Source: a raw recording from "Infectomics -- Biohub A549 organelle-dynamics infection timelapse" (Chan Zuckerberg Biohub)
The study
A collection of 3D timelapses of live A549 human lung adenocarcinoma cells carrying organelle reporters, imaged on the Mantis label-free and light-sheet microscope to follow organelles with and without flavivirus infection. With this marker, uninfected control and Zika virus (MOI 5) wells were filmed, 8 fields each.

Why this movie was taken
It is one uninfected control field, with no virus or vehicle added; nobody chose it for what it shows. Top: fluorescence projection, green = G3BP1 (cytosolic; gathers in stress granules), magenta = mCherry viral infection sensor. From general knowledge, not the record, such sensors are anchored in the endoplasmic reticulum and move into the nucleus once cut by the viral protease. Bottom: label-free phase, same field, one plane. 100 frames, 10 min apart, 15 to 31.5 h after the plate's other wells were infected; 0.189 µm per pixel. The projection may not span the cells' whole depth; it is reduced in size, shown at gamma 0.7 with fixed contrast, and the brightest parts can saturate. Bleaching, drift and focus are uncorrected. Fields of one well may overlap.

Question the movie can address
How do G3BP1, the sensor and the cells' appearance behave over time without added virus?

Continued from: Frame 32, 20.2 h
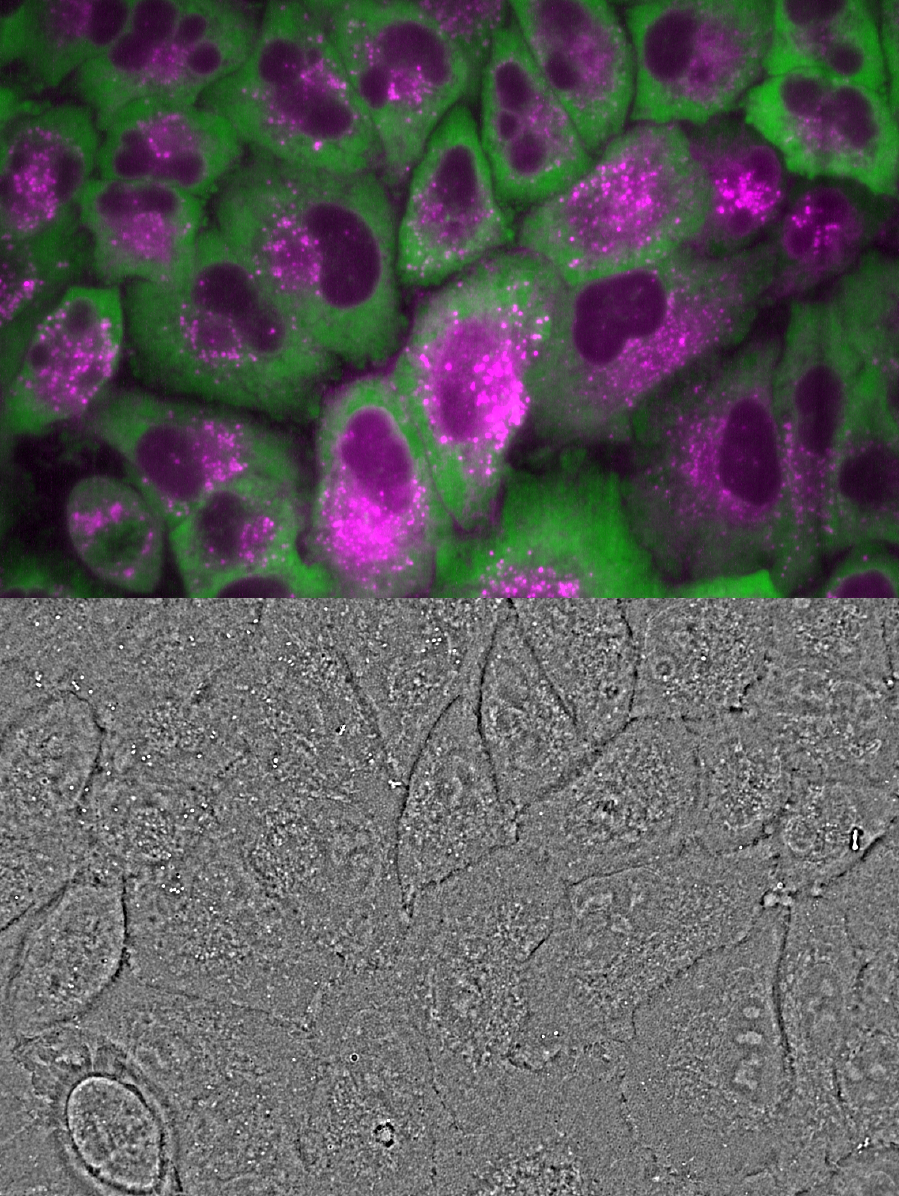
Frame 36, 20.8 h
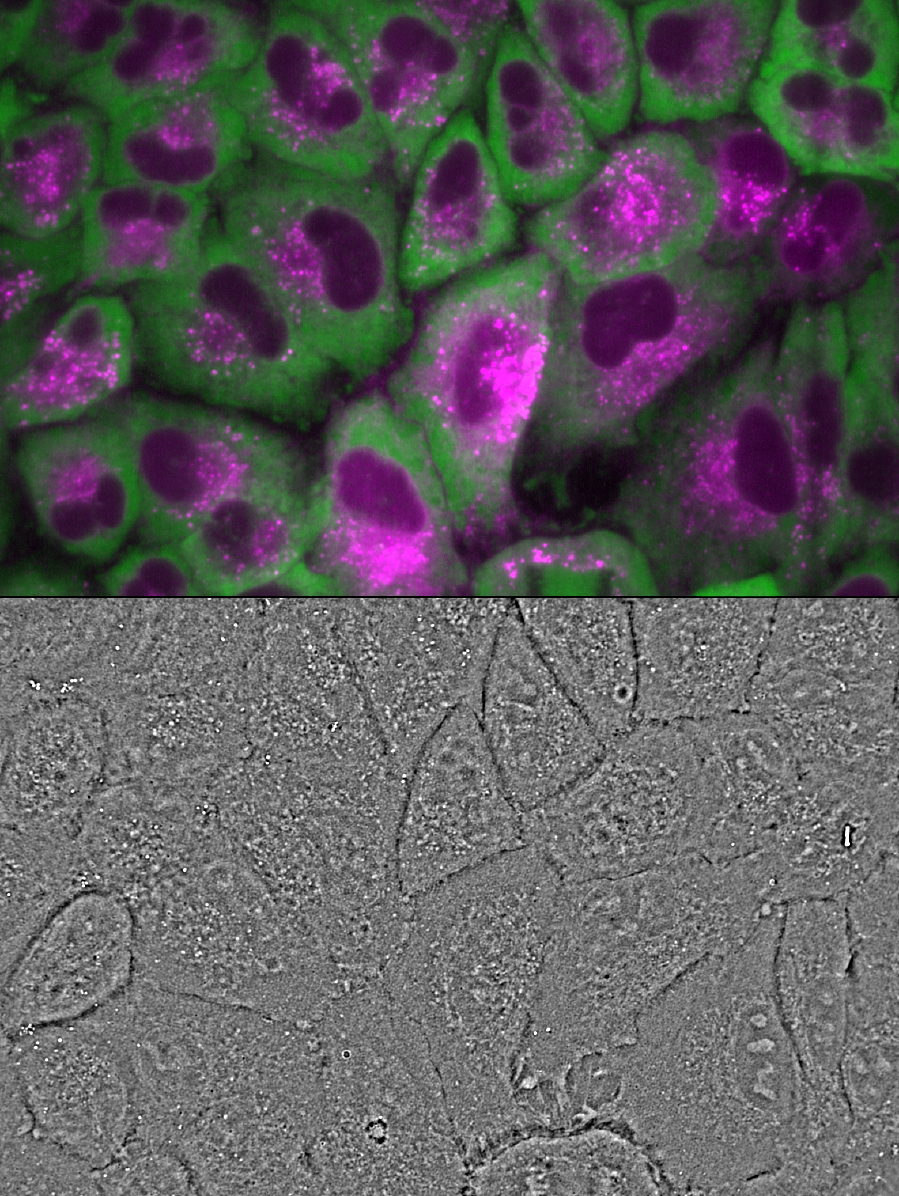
The lower-left cell has finished mitosis, and the G3BP1-rich cell at the lower edge is well into its own. By 20.3 h the first has elongated into two lobes with a blebbing margin, as expected during cytokinesis, and by 20.5 h it is two daughters. The inner one quickly spreads back over the former footprint and by 20.8 h has a lobed nucleus; its sister sits at the field edge. About half an hour separates the last visible nucleus from division, much as in the quick mitosis seen earlier nearby.

The second cell withdraws its broad lamella steadily into a sharp-edged dome, with fine strands around it in phase that are probably retraction fibres. At 20.8 h two dark parallel bars flank a G3BP1-filled centre, with sensor vesicles arching outside them. The bars are probably chromosome sets already separated in anaphase, with soluble G3BP1 filling the spindle midzone that keeps vesicles out; the field edge cuts off the rest. G3BP1-containing scraps in the vacated gap may be membrane remnants or neighbours' protrusions.

The G3BP1-poor daughters' nuclei have enlarged. Even these shape changes evoke no scattered G3BP1 granules or clear nuclear sensor gain.

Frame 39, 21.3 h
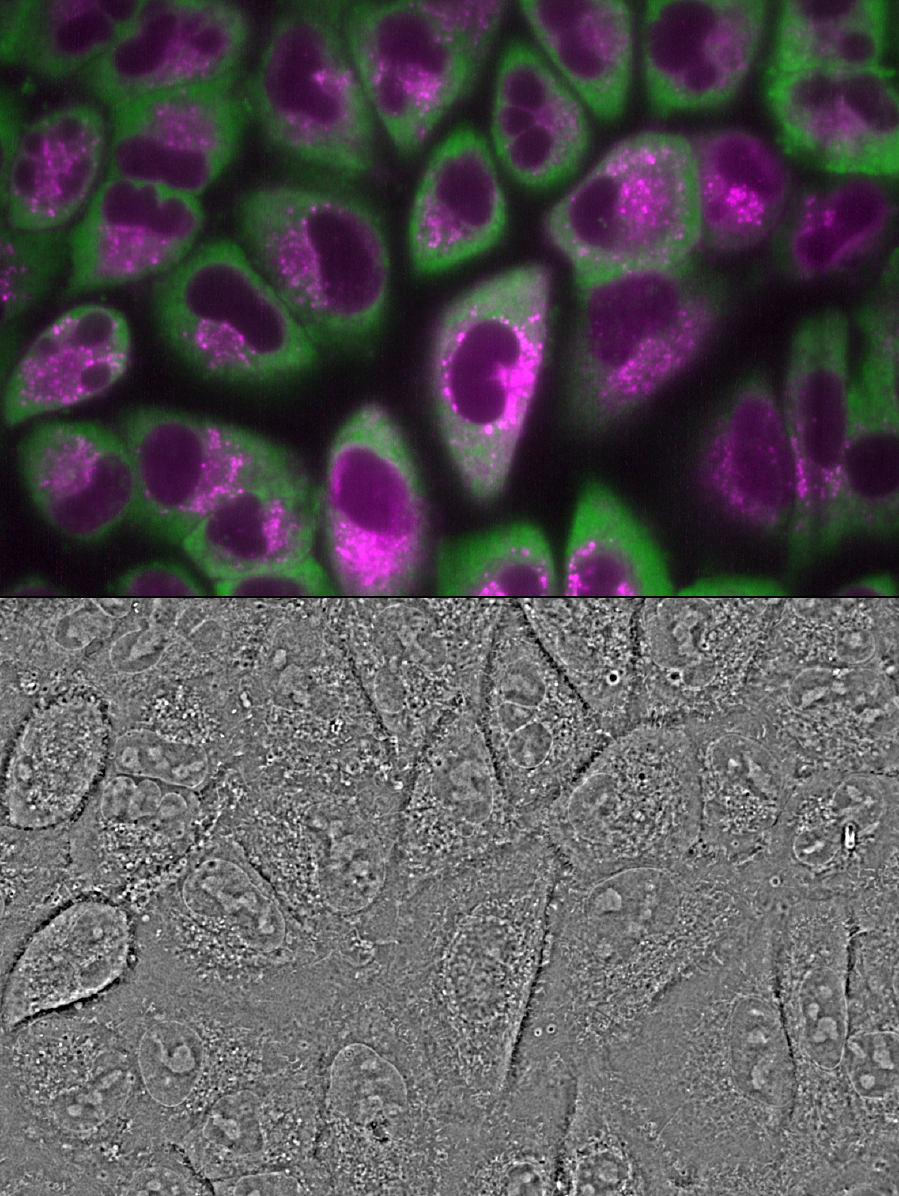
The G3BP1-rich cell at the lower edge has completed mitosis, and its daughters are already reclaiming the space. It was one dome at 20.8 h, with two dark bars that were probably separated chromosomes, and two daughters by 21.0 h, so cleavage took no more than about ten minutes. Both daughters receive sensor vesicles, packed around narrow dark centres that are probably re-forming nuclei and look larger by 21.3 h.

Respreading begins at once. G3BP1-filled fingers reach into the vacated gap at 21.0 h, and by 21.2 h broader, pointed lamellae occupy much of it. Actin-driven protrusion probably follows retraction fibres and adhesions left on the old footprint; the earlier scraps may have been part of these.

Focus rises at 21.3 h, so the sudden gaps between cells are not retraction. The central cell's vesicles now sit around a kidney-shaped nucleus and in its notch, again supporting layering rather than cleavage. G3BP1 still forms no scattered granules.

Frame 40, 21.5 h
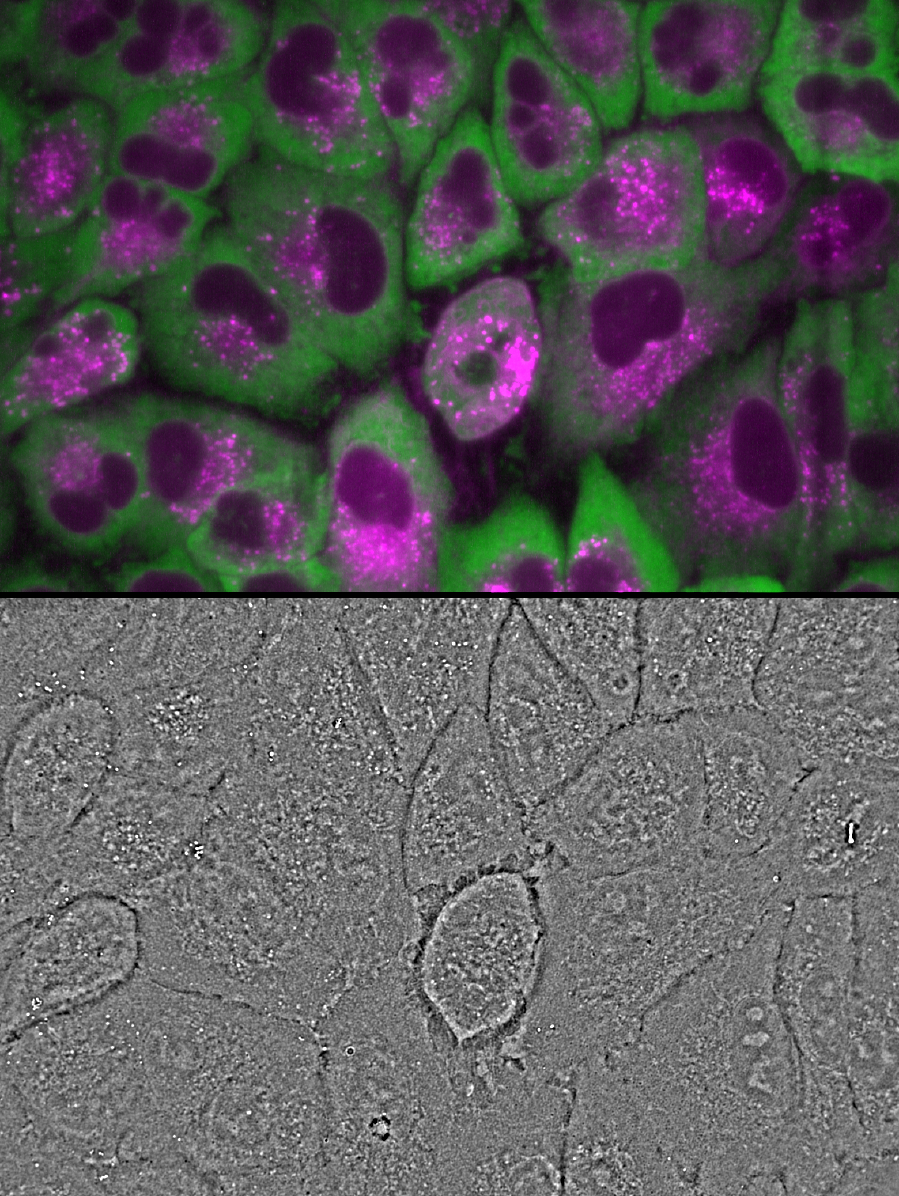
The central strong sensor expresser has probably entered mitosis. Within about ten minutes it withdrew both tapered ends into a compact, sharp-edged body, and its kidney-shaped nucleus gave way to G3BP1-filled cytoplasm, as expected after nuclear envelope breakdown. A small central patch still excludes the sensor but contains some G3BP1. This is probably spindle and chromosomes, which keep ER and vesicles out while soluble protein can enter. Most sensor vesicles remain packed to one side. Sensor now occupies much of the former nuclear area because the barrier is gone, so this is not evidence of cleavage. Death is less likely given the intact border, but division has yet to confirm it.

Phase shows a fringe around the cell, and faint sensor-bearing strands trail over its old footprint, probably retraction fibres. Small G3BP1-containing protrusions from neighbours border the vacated space. Elsewhere, lamellae reappear largely because focus has dropped again. G3BP1 stays free of scattered granules, even in the rounding cell.

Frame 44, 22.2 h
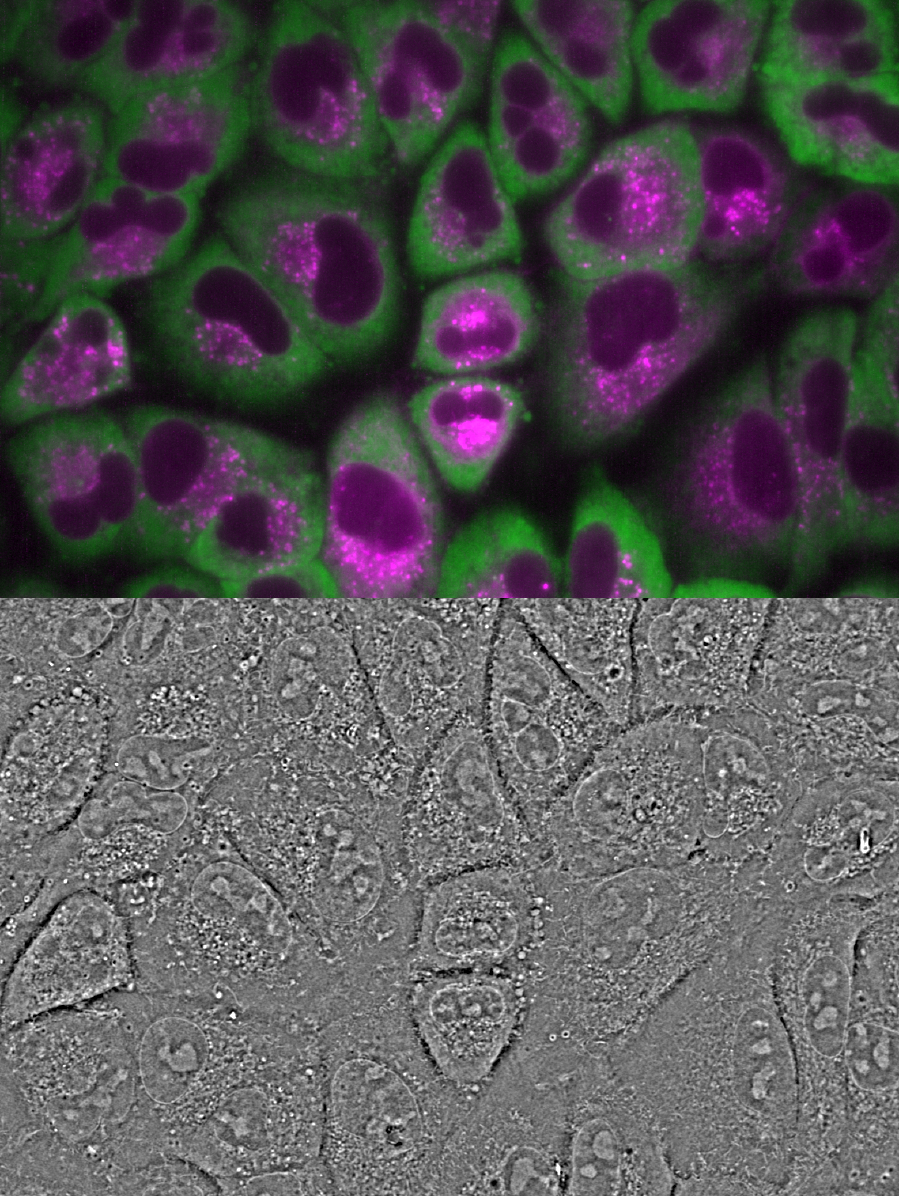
The central sensor-rich cell has divided, confirming the mitosis I suspected and ruling out death. It was nearly spherical by 21.7 h, with the vesicle-free zone drawn out into a bar, probably the metaphase plate and spindle. By 21.8 h two parallel bars, probably separated chromosome sets, flanked a deep furrow. The polar margins bulged into G3BP1-containing, sensor-poor blebs, probably cytosol pushed out by cortical contraction faster than organelles could follow. About half an hour separates its last visible nucleus from furrowing.

By 22.0 h both daughters had narrow dark nuclei, which by 22.2 h are larger and lobed, contain nucleoli in phase and exclude G3BP1, so the envelope barrier is back. Most vesicles cluster on each nucleus's outer side, away from the division plane. This mirror arrangement suggests they gather by dynein around centrosomes left at the old spindle poles.

The wider gaps at 22.2 h mostly reflect higher focus. No scattered G3BP1 granules form, and sensor stays weaker in the new nuclei than beside them, giving no sign of cleavage.

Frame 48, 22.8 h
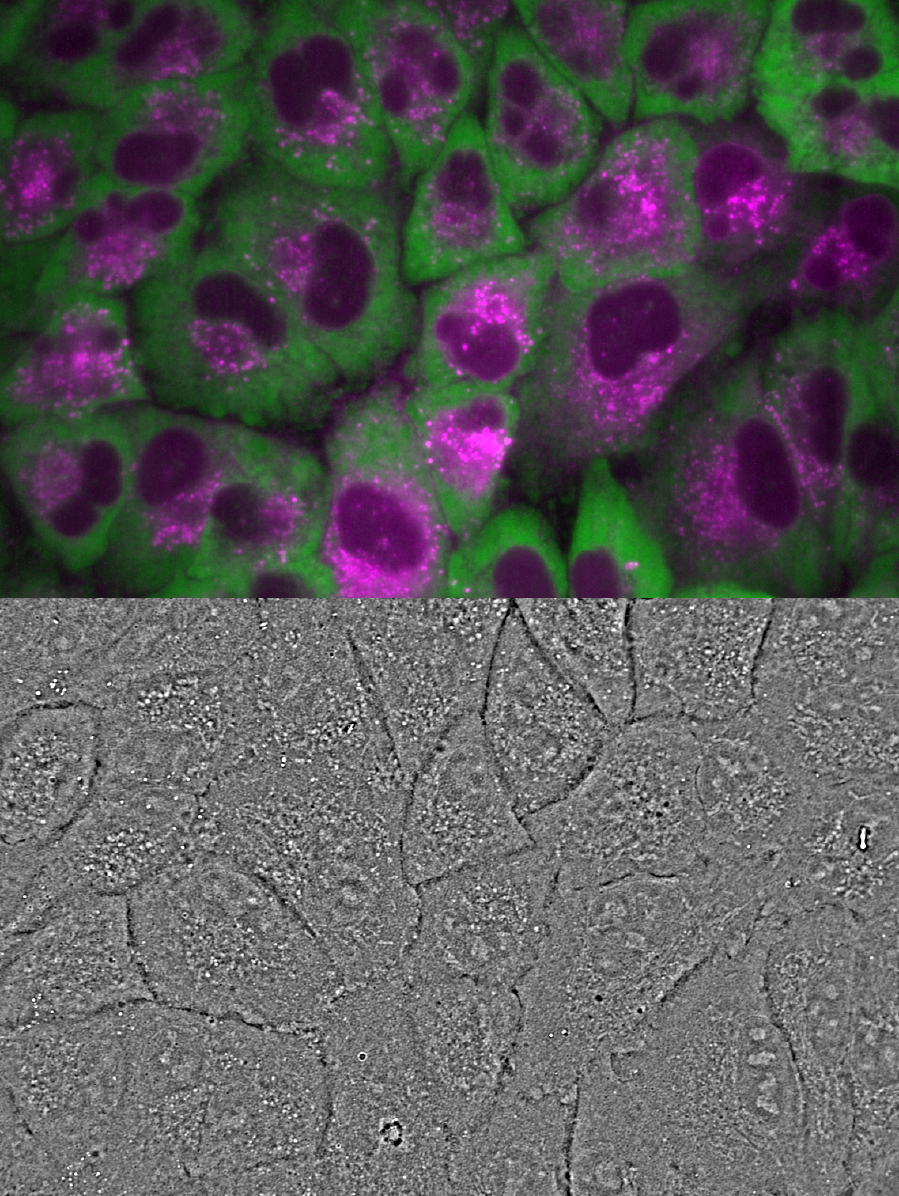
The central daughters are leaving their mitotic shape and rejoining the sheet. Both are still compact at 22.2 h. Over the next half hour the upper one extends a G3BP1-filled corner between its neighbours, while the lower one draws out a tail away from its sister. Their dark phase borders fade over several frames, so this is more than the single drop in focus at 22.3 h. Adhesions and actin-driven lamellae are probably rebuilding as cortical tension falls.

The upper nucleus changes from a narrow, lobed bar to a larger, rounder kidney shape, probably as chromatin decondenses and import inflates it. Its sensor vesicles loosen from a tight cluster but stay mostly on the outer side. In the lower daughter they increasingly overlie the nucleus, so its apparent shrinkage is probably masking by layered vesicles. The mirror symmetry I noted is therefore temporary.

G3BP1 remains smooth throughout this recovery, and the upper nucleus still excludes most sensor, giving no sign of stress granules or cleavage.

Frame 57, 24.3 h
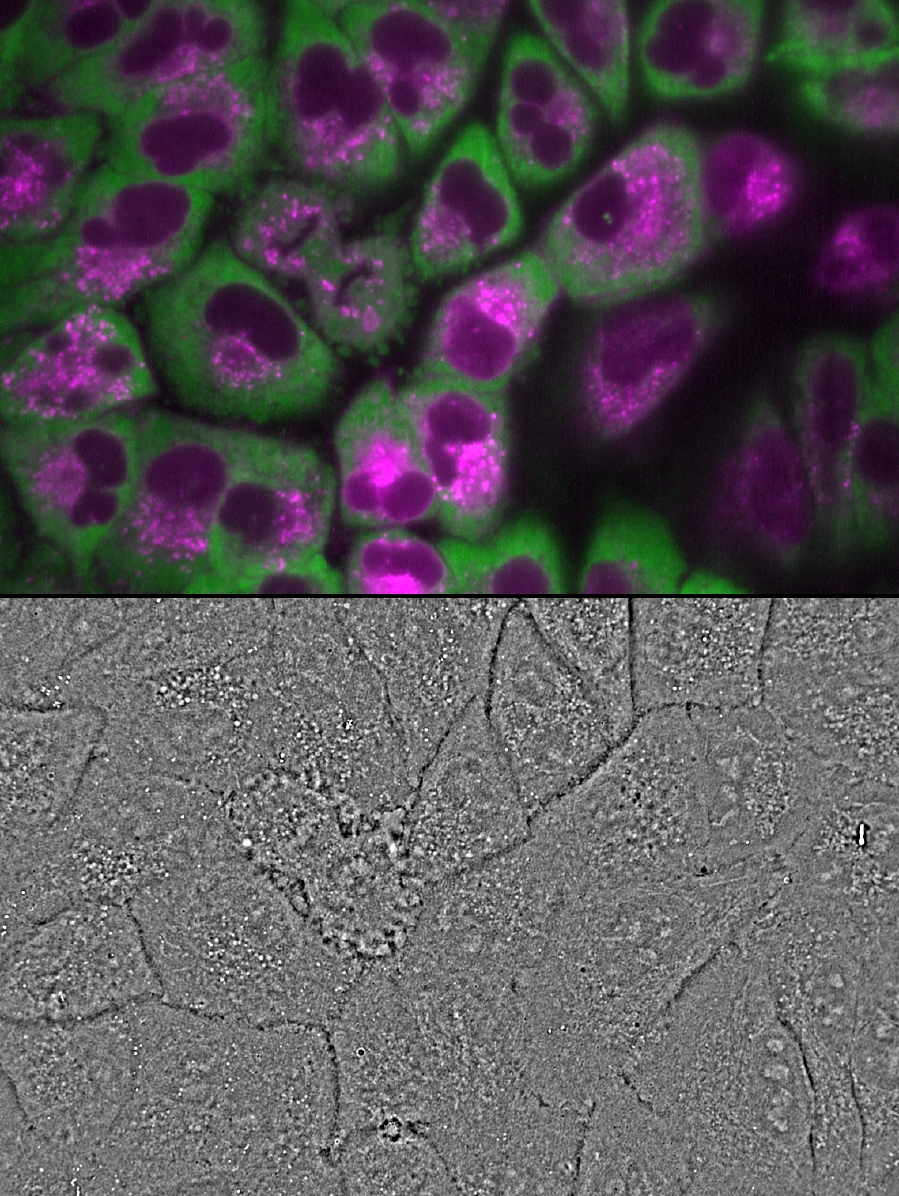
Two more neighbours have gone through mitosis. The strong sensor expresser at the lower edge still had a nucleus at 23.3 h but by 23.7 h was round, with a dark bar that was probably its metaphase plate. At 23.8 h two bars had separated, and G3BP1 filled the space between them while the sensor stayed in a surrounding shell. Soluble protein probably permeates the central spindle, which keeps out ER and vesicles. By 24.0 h there were two daughters, and by 24.3 h their lobed nuclei have vesicles packed on the sides facing away from each other, repeating the earlier mirror arrangement and supporting gathering at the old spindle poles.

The flat upper-left cell kept its nucleus until 23.8 h, was spherical at 24.0 h, and is now furrowing around two curved bars. Its G3BP1-containing beads at the margin match blebs in phase, so they are not stress granules.

The lower central daughter's nucleus is broad again, consistent with vesicle masking earlier. Higher focus explains the wide gaps at right.

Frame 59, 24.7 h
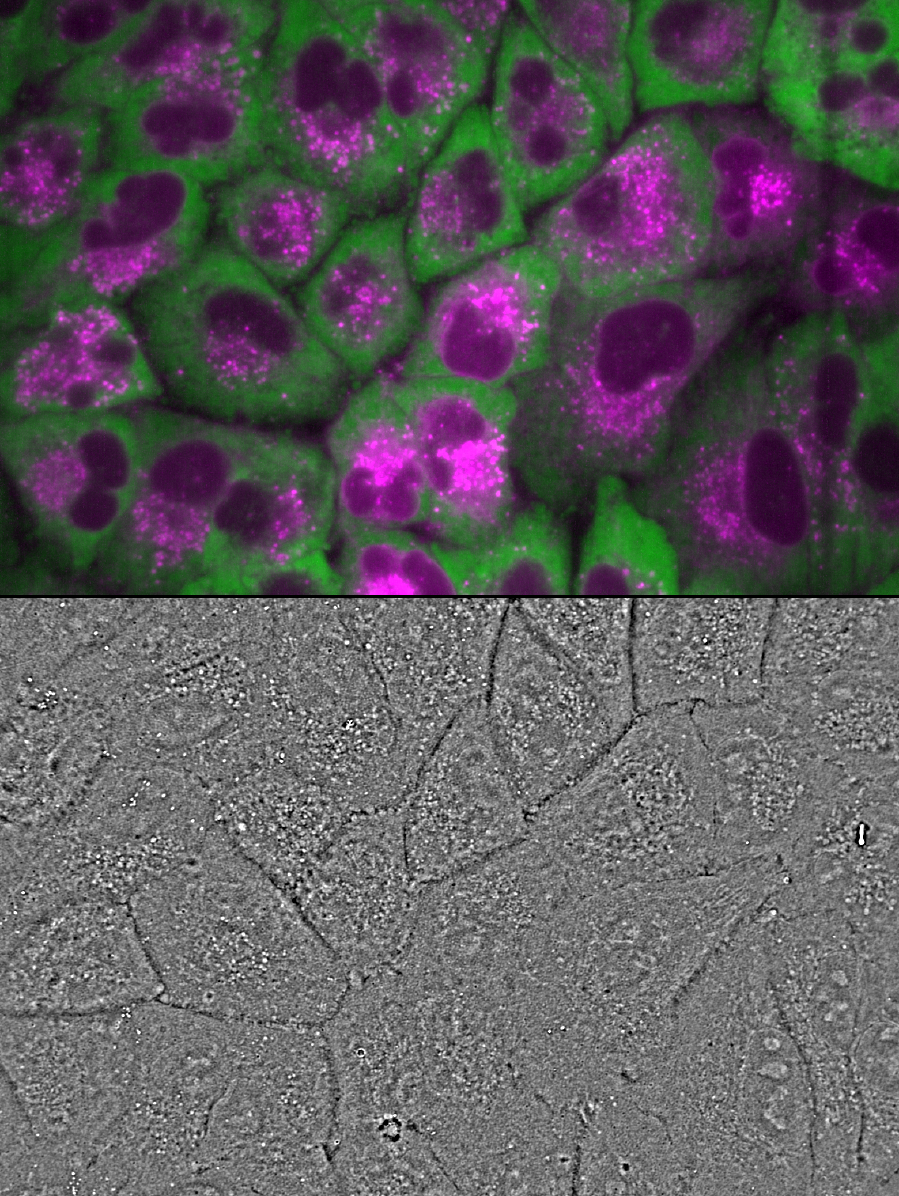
The upper-left cell has completed cytokinesis, and its daughters are already settling into the sheet. Its deep furrow and blebbing margin at 24.3 h gave way by 24.5 h to two compact, smooth-edged cells, whose dark phase borders had partly faded by 24.7 h. The beads of G3BP1 vanished with the blebs, which supports reading them as cytosol-filled protrusions rather than stress granules. Blebs probably subside as cortical actomyosin tension falls and the membrane reattaches to its cortex.

Sensor vesicles now gather centrally over each daughter's small, partly masked nucleus, without the clear mirror arrangement of earlier divisions. Vesicles beneath the nuclei could hide it, because focus has dropped; that drop also explains why lamellae refill the right-hand gaps. In the lower-edge daughters, vesicles still lie mostly on opposite outer sides.

A G3BP1 speck within one right-central nucleus at 24.3 h fades from view as focus drops. At its clearest it was about 1.4 times as bright as the surrounding cytoplasm, more than a simple fold filled with cytoplasm would give, so a small G3BP1-rich inclusion in or against the nucleus is more likely. No scattered granules or nuclear sensor gain appear.

